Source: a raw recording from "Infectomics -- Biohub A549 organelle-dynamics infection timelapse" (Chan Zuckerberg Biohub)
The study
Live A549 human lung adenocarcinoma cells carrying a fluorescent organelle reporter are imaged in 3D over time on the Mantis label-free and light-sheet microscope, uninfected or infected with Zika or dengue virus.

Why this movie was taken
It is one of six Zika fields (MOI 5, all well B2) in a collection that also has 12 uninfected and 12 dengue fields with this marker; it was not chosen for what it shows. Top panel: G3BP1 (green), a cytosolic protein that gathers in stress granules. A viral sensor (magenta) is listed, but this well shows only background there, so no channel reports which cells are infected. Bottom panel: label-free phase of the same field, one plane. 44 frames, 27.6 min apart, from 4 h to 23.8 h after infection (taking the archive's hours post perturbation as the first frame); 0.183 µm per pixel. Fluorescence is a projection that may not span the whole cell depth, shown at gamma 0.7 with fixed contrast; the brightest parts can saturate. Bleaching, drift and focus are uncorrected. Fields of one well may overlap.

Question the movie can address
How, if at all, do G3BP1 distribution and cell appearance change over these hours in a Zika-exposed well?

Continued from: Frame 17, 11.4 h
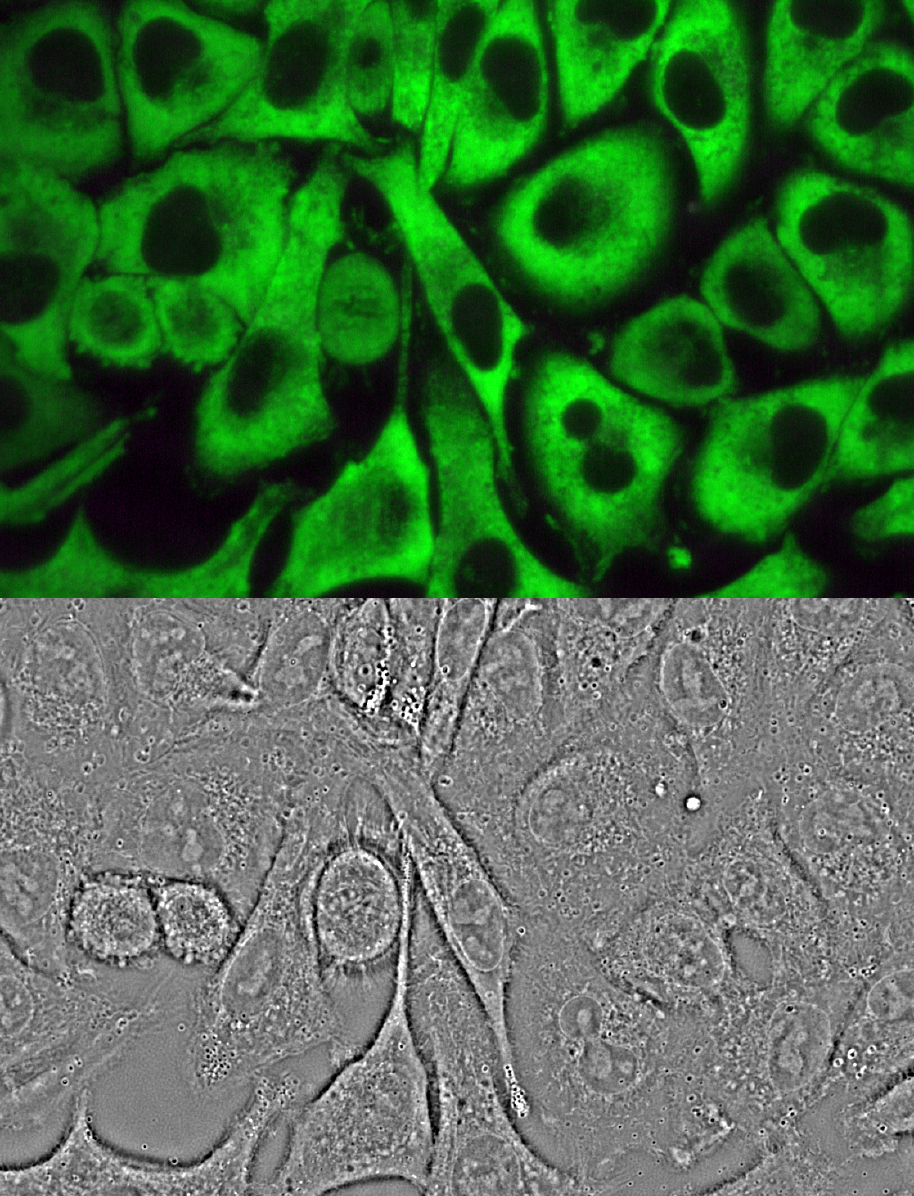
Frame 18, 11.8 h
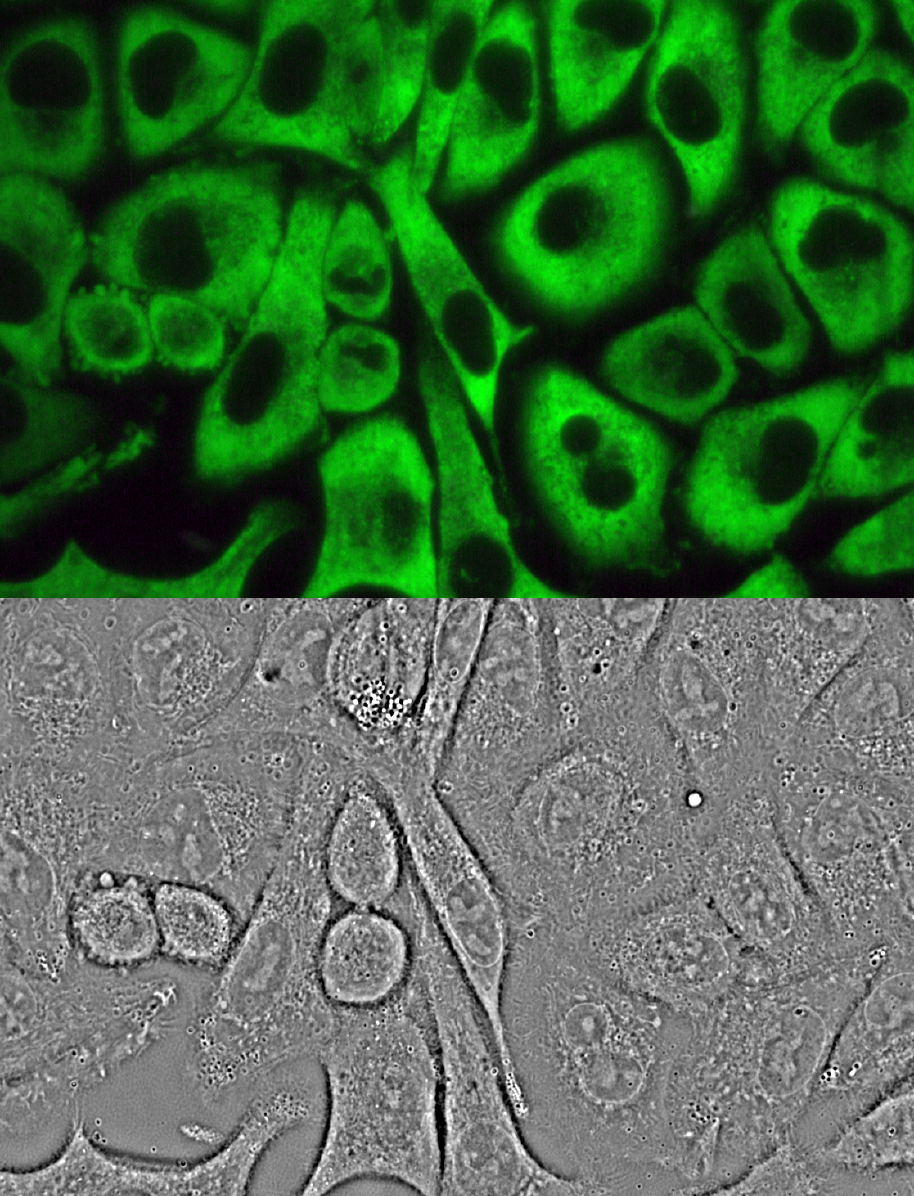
The dividing cell below the junction completes chromosome separation along its mother's long axis, as the metaphase plate predicted. The single sphere at 11.4 h is now two daughters end to end, closely apposed with smooth outlines. Each holds a curved, G3BP1-poor body near its sister, its concave side facing away, probably a chromosome mass or re-forming nucleus. The position suggests that the nuclei have moved back toward the division site after anaphase, as reported in other cells, though that movement fell between frames.

The blebbing left pair remains round about four hours after dividing, now with larger protrusions on one daughter. This strengthens the case for a cell-specific spreading defect or early damage, with infection status unknown. The triangular cell loses its apical thread and becomes blunt and block-like, probably because the tip adhesion released. The spindle cell extends a short lateral spike. The brightest extracellular clump is gone, consistent with loose shed material. Within cells G3BP1 stays diffuse, so there is still no stress granule response.

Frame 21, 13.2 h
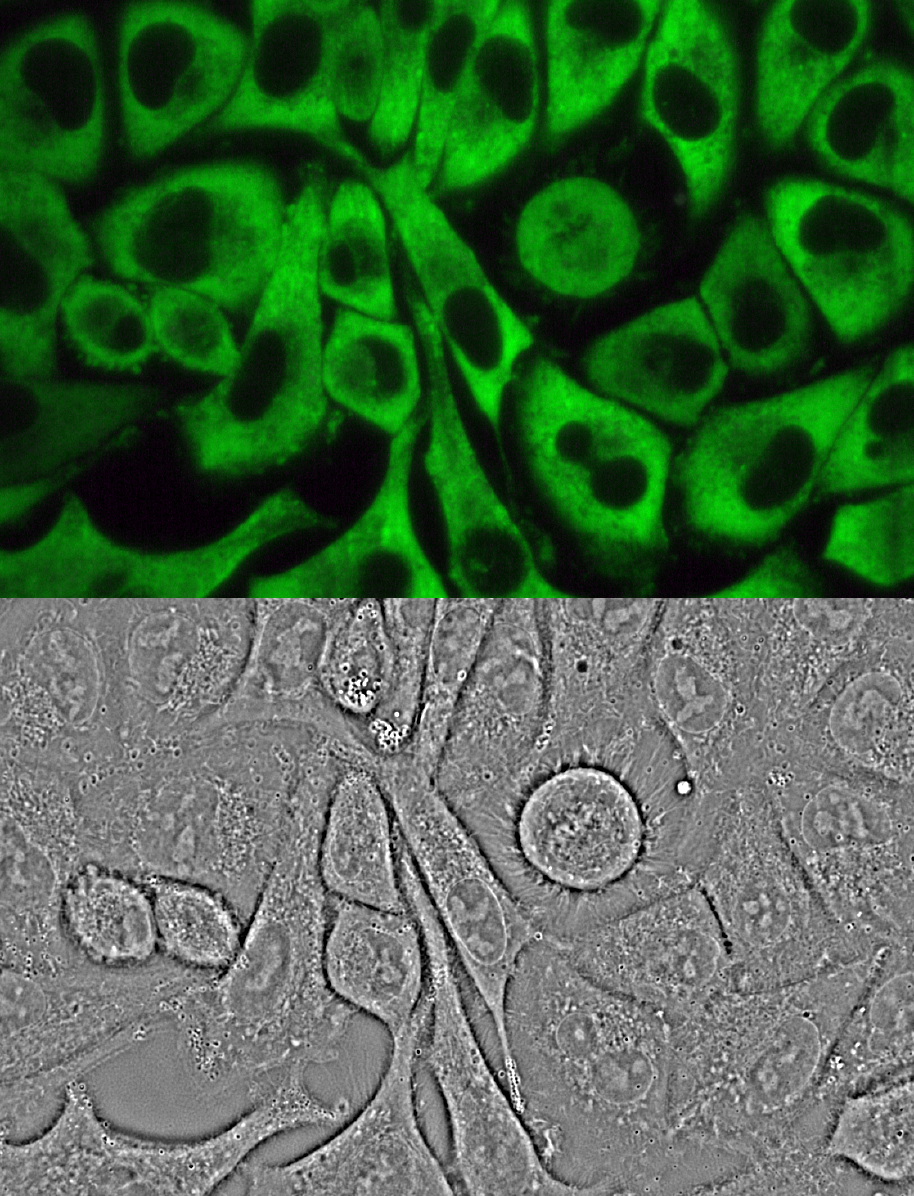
Another cell enters mitosis: the large, well-spread cell beside the spindle cell still has a dark nucleus at 12.7 h. By 13.2 h it is a sphere ringed by retraction fibres, and G3BP1 fills it more dimly around irregular dark streaks, probably condensed chromosomes not yet on a clear plate.

The end-to-end daughters re-form nuclei that progressively exclude G3BP1, although a G3BP1-bearing patch persists over the lower one's, perhaps cytoplasm in a nuclear fold. They become angular and meet along a straight contact by 13.2 h, respreading more slowly than the centre-right pair. The left pair still blebs about 5.5 hours after dividing, but one daughter now tapers toward its neighbour, perhaps the start of delayed spreading.

The block-like cell moves its nucleus and body downward and spreads laterally, while its upper end narrows into a tail still reaching the lower daughter. This supports reversed migration, with the rear adhesion holding.

G3BP1 remains diffuse in interphase cells, so there is still no stress granule response.

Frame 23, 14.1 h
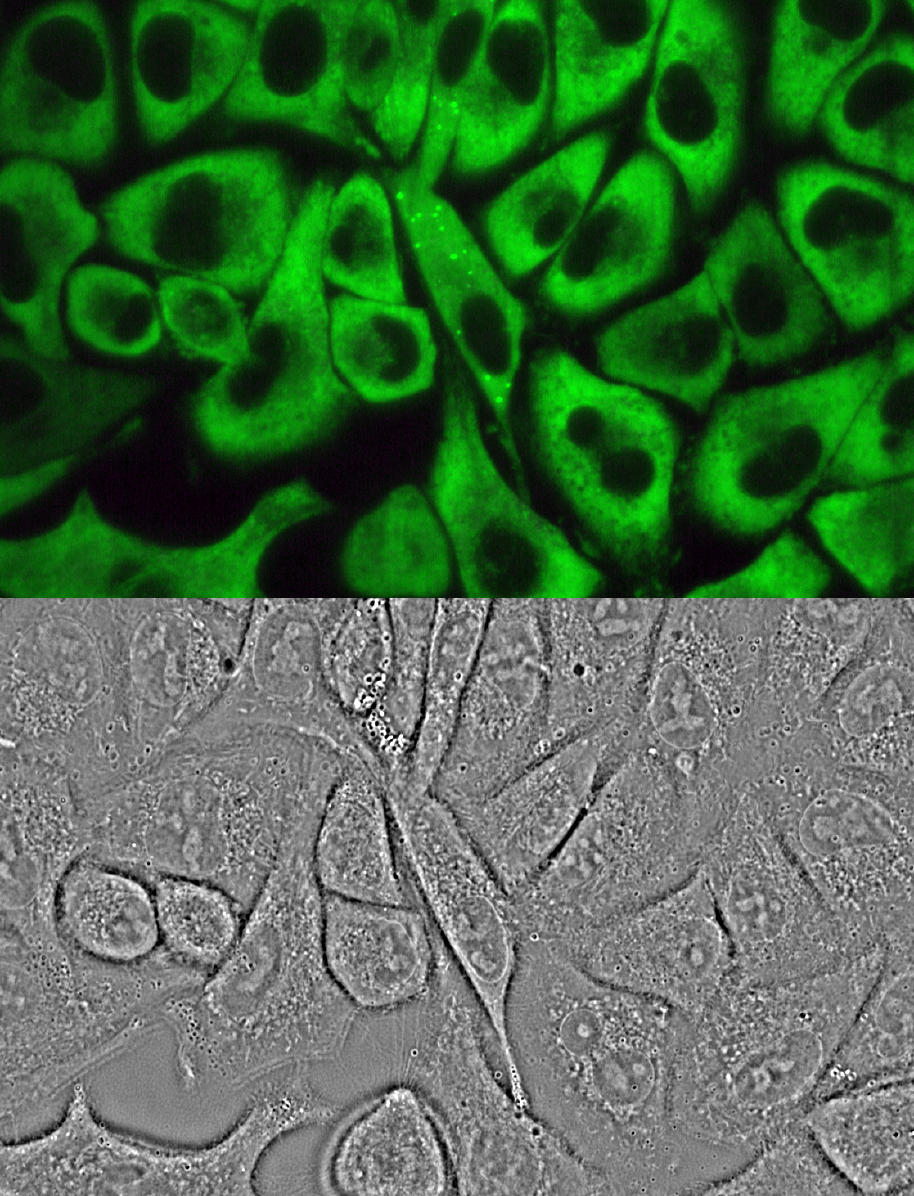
The central spindle cell now mounts what looks like the first G3BP1 granule response in this field. Smooth at 13.2 h, its cytoplasm carries many fine G3BP1 puncta by 13.7 h, at both ends and beside the nucleus. By 14.1 h these are fewer, larger and more distinct, consistent with granules fusing or coarsening. The narrow cell meeting it at the junction also gains puncta by 13.7 h; shared timing could mean sisters, a cytoplasmic connection or a common local stress. They may be stress granules from stalled translation, with PKR sensing viral RNA a plausible trigger. In A549 cells, however, double-stranded RNA can instead make small G3BP1 foci through RNase L, without PKR or eIF2α phosphorylation [PMC7008361]; one marker cannot separate these, and infection is unproven. Neighbours stay diffuse, and much G3BP1 remains dispersed in the responders.

Division continues elsewhere: the mitotic cell beside the spindle cell is two spreading daughters by 13.7 h, with clearer nuclei by 14.1 h. The block-like cell rounds up, losing its tail and dark nucleus, probably entering mitosis. The left pair's blebs subside, though both cells remain compact, which weakens the early damage reading.

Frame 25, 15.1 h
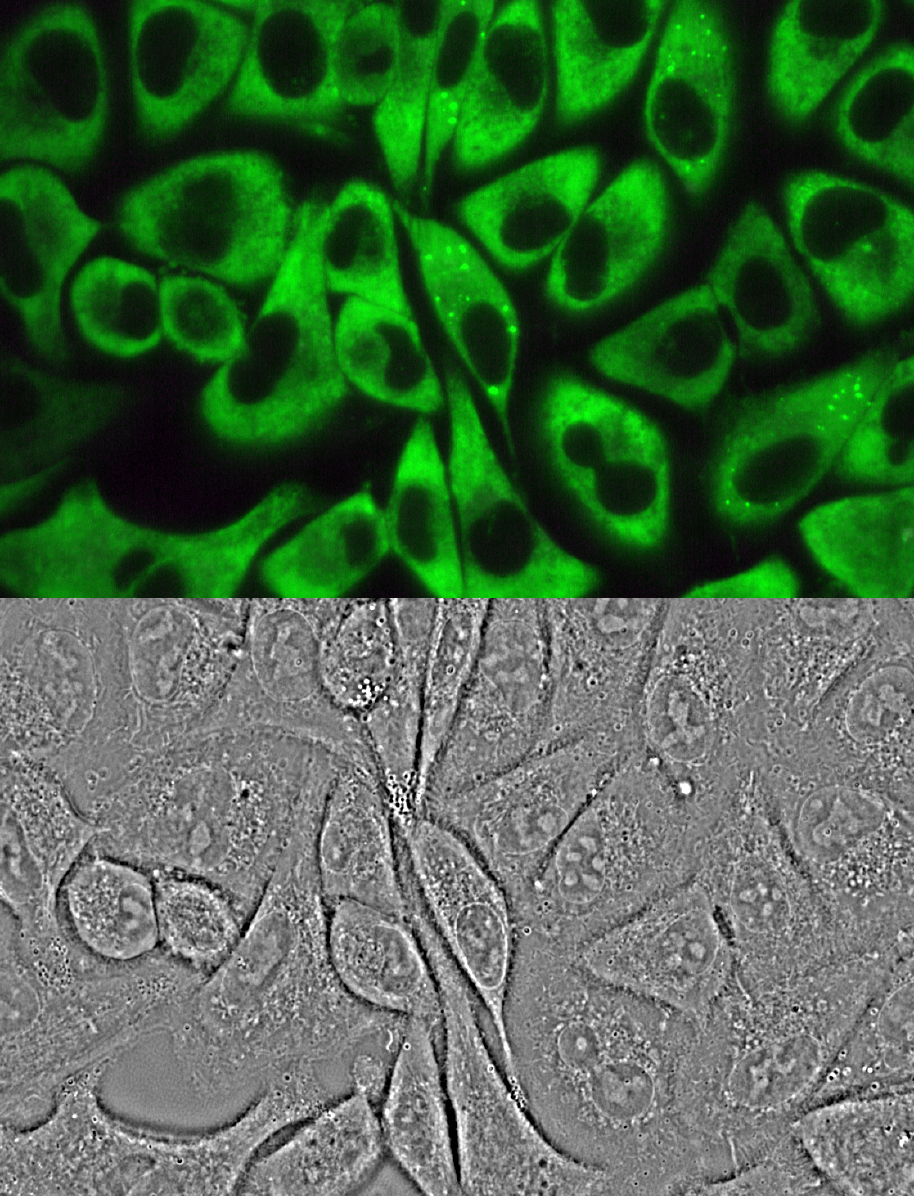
The G3BP1 granule response is spreading through the field cell by cell. The elongated cell at the upper right, smooth at 14.1 h, carries many puncta by 14.6 h, and the broad cell at the lower right follows, with a cluster at one end and smaller specks around the nucleus by 15.1 h. Both are separated from the spindle cell by neighbours whose G3BP1 stays diffuse, which weakens a shared connection or purely local stress as the general explanation. Viral RNA crossing a sensing threshold at different times in individual cells is plausible, but infection remains unmarked. The spindle cell keeps its granules, now including larger ones against the nucleus, and its junction partner retains a few large ones, so both responses have lasted more than an hour.

The block-like cell did divide: two daughters are present by 14.6 h, and the rounder one has spread by 15.1 h. Nearby, the nucleus of the lower end-to-end daughter now curves around its G3BP1 patch, supporting a cytoplasmic indentation. G3BP1 outlines narrow widely while phase shows cells still spread, suggesting a focus shift, not shrinkage.

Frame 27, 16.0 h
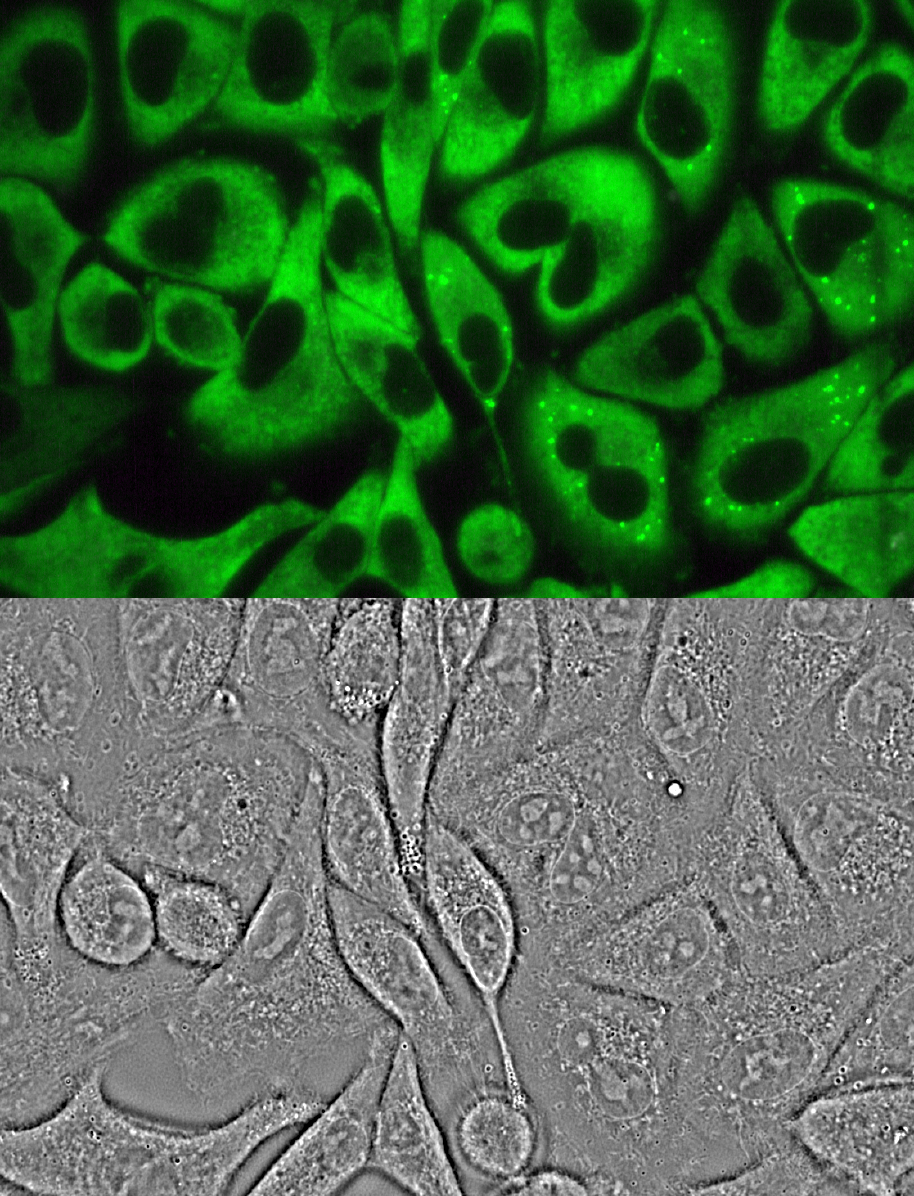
The G3BP1 granule response recruits two more cells, while earlier responders keep some of their granules. The presumed binucleate cell and the broad cell at the right edge, both largely smooth at 15.1 h, show puncta by 15.5 h that are brighter and more distinct by 16.0 h. Staggered onset among cells still adjoining diffuse neighbours suggests individual sensing thresholds, although infection remains unmarked. The spindle cell has fewer, clustered granules, perhaps from fusion or partial disassembly. Its junction partner also keeps a few bright ones but loses contact with it, as a narrow, smooth cell slides down between them.

The two sisters born beside the spindle cell at about 13.7 h now appear to merge. Their boundary is clear through 15.5 h, but by 16.0 h G3BP1 runs continuously around both nuclei, leaving only a cleft at one end. Failed abscission with late furrow regression, a little over two hours after division, explains this best; virus-driven fusion is a much weaker guess.

Below, a spread cell rounds up around dark chromosome streaks by 15.5 h. By 16.0 h a sphere of roughly half that volume remains, with another rounded cell at the lower edge, so it probably divided.

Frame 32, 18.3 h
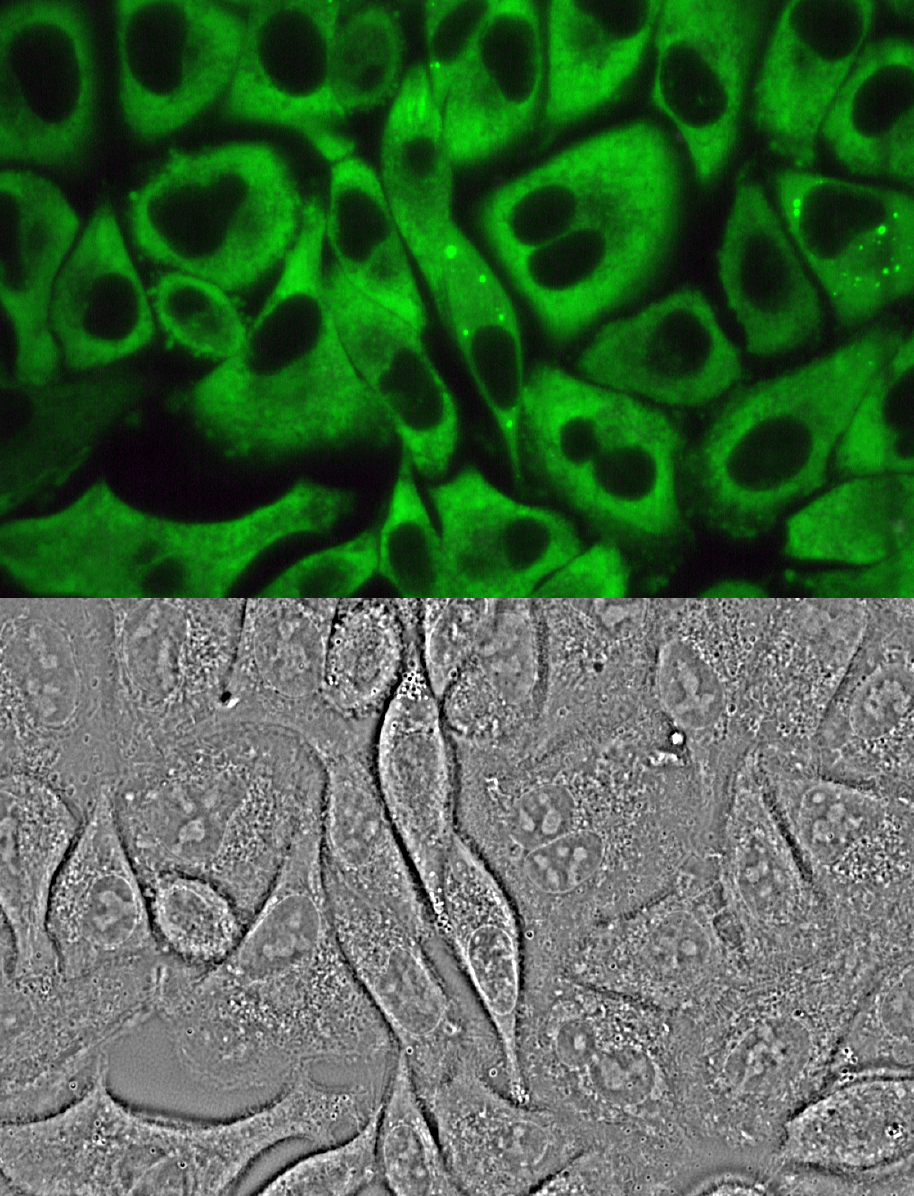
The G3BP1 granule response now reverses in half of the responders. In the binucleate cell, puncta are still plentiful at 16.4 h, dwindle through 17.4 h and are gone by 17.8 h, roughly two hours after they appeared. The broad lower-right cell and the upper-right elongated cell also become smooth by 18.3 h. A focus change alone is unlikely, because the right-edge cell keeps many granules, some enlarged, while the spindle cell and its former junction partner keep a few. The smooth narrow cell that slid between those two now lies against the spindle cell.

If these are stress granules, translation has probably resumed where they dissolved, perhaps through GADD34-driven eIF2α dephosphorylation; viral antagonism is also possible, and Zika is reported to speed that dephosphorylation [PMC6613768]. In interferon-treated, hepatitis C virus-infected cells, granules cycle on and off this way [PMC4996823], so they could return here.

The merged cell closes its cleft and its two nuclei press together, supporting a single binucleate cell over overlap. One left daughter finally spreads into a triangle with a clear nucleus, weakening the damage reading for it; its presumed sister stays compact. The presumed post-mitotic cell at the bottom flattens and re-forms a G3BP1-dark nucleus.

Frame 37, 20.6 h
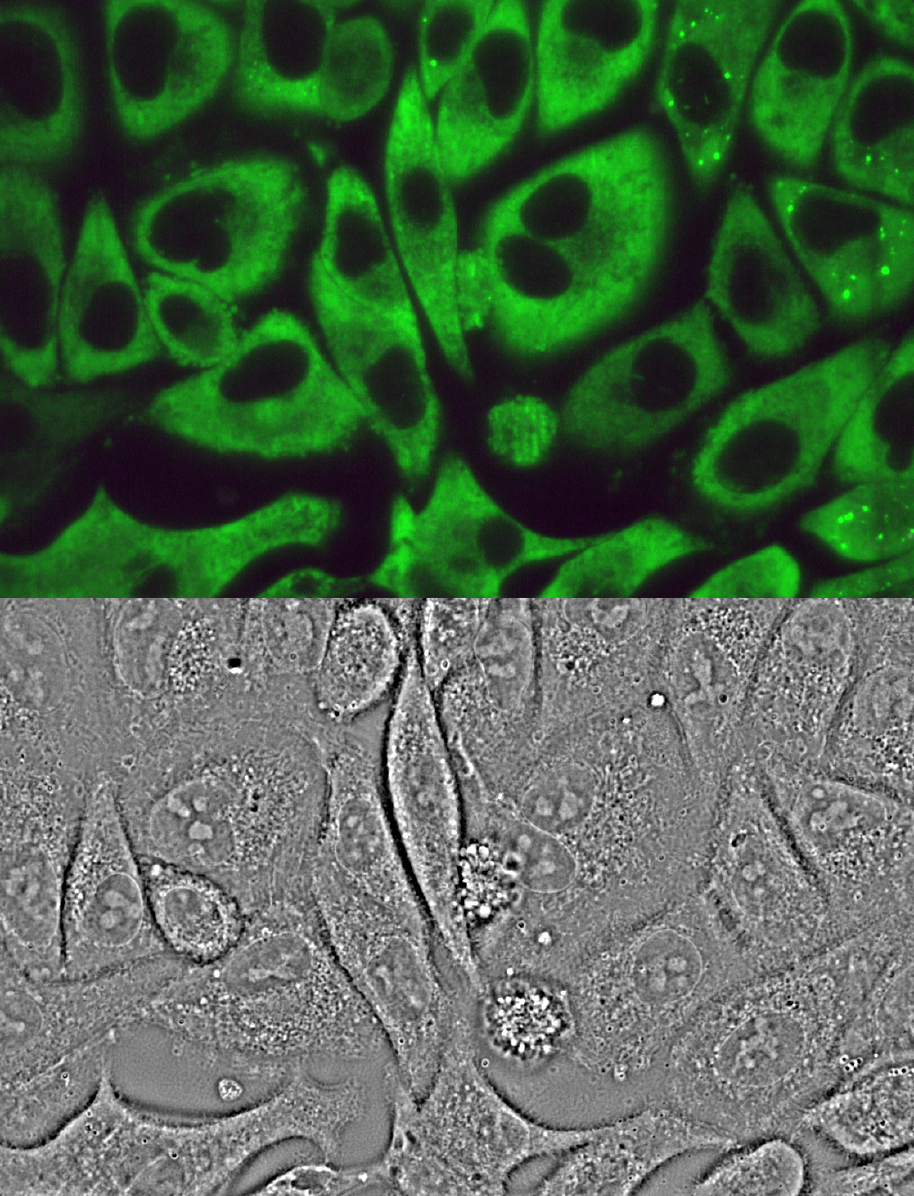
Two granule responders now appear to die, the first convincing deaths of attached cells here. The binucleate cell, whose granules had resolved, goes from spread at 18.3 h to a sphere with large blebs by 18.7 h. It never divides and shrinks to a compact, mottled body by 20.6 h. The spindle cell, still carrying granules, collapses the same way between 19.2 and 19.7 h, and small fragments lie nearby. Both remnants retain G3BP1, which fits apoptosis better than immediate lysis. Zika can kill A549 cells by apoptosis, though usually nearer 48 h [PMC8835863], and infection is unmarked. Granule dissolution therefore did not guarantee recovery. The spindle's junction partner survives with a few bright granules, and the smooth narrow cell that lay against the spindle cell also survives.

In the upper-right elongated cell, granules return by 19.7 h and are larger by 20.6 h, supporting cycling stress. A cell at the right edge, just above the right-edge responder, and a lower right-edge cell gain puncta by 20.1 h, so recruitment continues. The right-edge responder keeps large granules, while the broad lower-right cell and the merged cell stay smooth.

